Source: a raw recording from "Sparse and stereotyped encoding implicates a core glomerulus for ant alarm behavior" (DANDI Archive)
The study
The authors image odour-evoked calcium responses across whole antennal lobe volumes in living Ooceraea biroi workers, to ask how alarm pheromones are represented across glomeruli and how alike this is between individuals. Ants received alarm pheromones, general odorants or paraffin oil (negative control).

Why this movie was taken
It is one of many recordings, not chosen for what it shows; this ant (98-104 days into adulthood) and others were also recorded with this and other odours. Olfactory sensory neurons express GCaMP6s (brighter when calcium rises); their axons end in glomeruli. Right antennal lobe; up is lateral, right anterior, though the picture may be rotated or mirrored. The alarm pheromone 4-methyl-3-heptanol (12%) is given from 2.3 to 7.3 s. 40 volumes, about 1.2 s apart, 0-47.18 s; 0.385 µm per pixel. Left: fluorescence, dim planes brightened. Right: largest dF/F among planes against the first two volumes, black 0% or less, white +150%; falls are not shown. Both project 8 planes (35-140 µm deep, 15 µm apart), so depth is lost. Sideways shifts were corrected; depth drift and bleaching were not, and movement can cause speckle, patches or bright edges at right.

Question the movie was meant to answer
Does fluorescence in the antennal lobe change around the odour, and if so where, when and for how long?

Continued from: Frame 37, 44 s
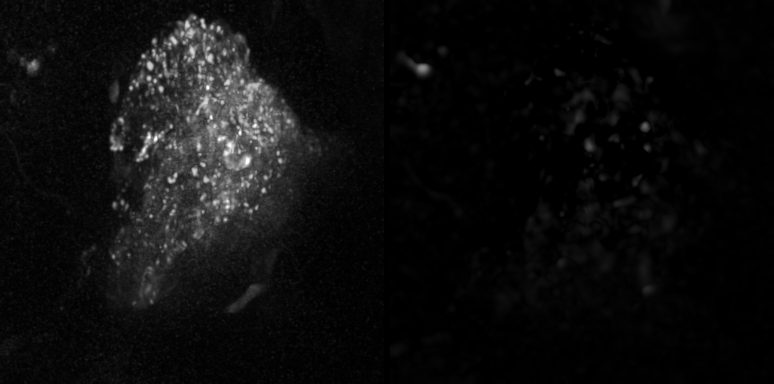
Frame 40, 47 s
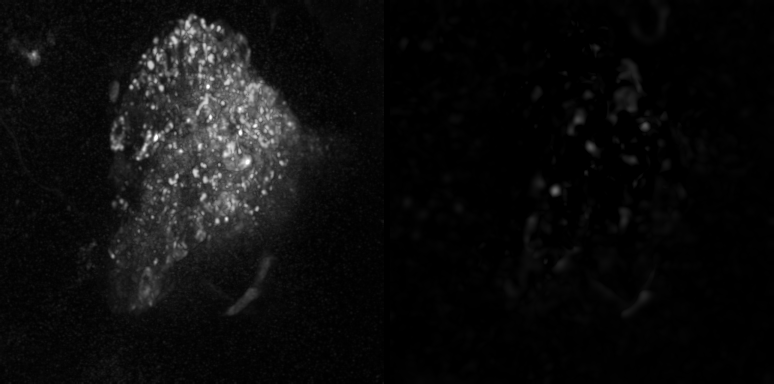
The sensory axons end the recording with no new calcium rise that can be tied to the alarm pheromone, forty seconds after it was shut off, while small brain movements continue. The medial anterior-edge spot that rose during the odour is now back near baseline. The cell-like spot outside the lobe loses its apparent rise between 45 and 46 s as it moves back toward its baseline position, although it stays as bright as before. The compact spot inside the rounded cluster survives to the end at about a third above baseline, leaving steady calcium in a few terminals possible there but unproven; it arose long after the odour.

A smooth patch grows along the lateral-anterior border by 47 s, but a curved rise beyond that border and a returning V in the outside strand accompany it, favouring displacement. A posterior spot also appears in one volume.

This does not show that the ant failed to detect the odour. Small, brief or depth-limited responses could be hidden by movement, and falls were not shown.

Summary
Olfactory sensory neurons carry odour signals from the antenna to glomeruli in the antennal lobe, where they excite projection neurons. GCaMP6s here reports calcium only in the sensory axons. These axons glowed as dense puncta throughout. While 4-methyl-3-heptanol was on (2.3-7.3 s), they showed scattered, mostly short-lived rises and, at 6 s, a broad lateral-anterior arch that had largely gone by 8 s. Similar arches returned at 11, 36 and 39 s, usually as puncta or structures outside the lobe also changed, so displacement explains them better than odour input. One compact spot at the anterior edge, just medial to the rounded cluster, behaved differently: it appeared at 5 s, stayed at about 55-60% from 6 to 11 s, and sank to about 30% at 19-23 s and 10% by 27 s.

The brain moved repeatedly. At 18 s, and more mildly at 28 s, the lobe deformed and apparent rises traced its anterior and medial border; both reversed within one volume, at 19 and 29 s. From 31 to 35 s the pattern held almost still, then stepped at 36 s. A second compact spot, inside the rounded cluster, came up after the 28 s jerk and lasted to 47 s, so it had no link to the odour.

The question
This movie answers only in part. Fluorescence does change around the odour, but I saw no rise that fills a glomerulus. The best candidate is the medial anterior-edge spot. Its start about 3-4 s after switch-on is not late: related work reports a 3 s delivery delay [PMC11265976], and in another ant, recorded in the same way with 4-methyl-3-hexanol, whole glomeruli rose from 6 s and faded over tens of seconds, much like this spot. Against it, the spot is only about 4 µm across, beside 7-13 µm for those glomeruli; another recording of this same ant with the same odour shows no matching rise there; and the later spot inside the cluster shows that movement can also leave a lasting rise. Its weaker lateral neighbour varied with nearby streaks, and the arch recurs long after odour-off, so neither is convincing. The largest rises, at 18 and 28 s, are most likely movement. Few responding glomeruli would be expected anyway, since alarm pheromones activate the lobe sparsely [PMC11265976]. A small, brief or depth-limited response could be hidden, and falls were not shown. One possible local response is suggested, none is demonstrated, and none is excluded.

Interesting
1. The brain made two abrupt, reversible jerks about ten seconds apart, among smaller shifts. At 18 s the lobe's lateral tip drew back by about 18 µm. The movement is clear; its cause is not. Muscle contraction, haemolymph pumping or alarm-related struggling are possible. Faster imaging with muscle recording, compared across paraffin oil and odour trials, could separate these.

2. The strand outside the lobe sometimes changed while the puncta stayed still (33-34 s), so it probably moves partly independently. It might be a trachea, nerve or muscle fibre; I am unsure which, or whether it carries GCaMP6s. Imaging at another wavelength for autofluorescence, then staining, would help.

3. The medial anterior-edge spot rose and faded at the right times but is small. It might be the edge of a responding glomerulus caught by planes 15 µm apart, or a displaced terminal. I lean only slightly toward sensory input. The unused planes between these eight, and the other trials of this ant and odour, would show whether a whole glomerulus lights up beside it.

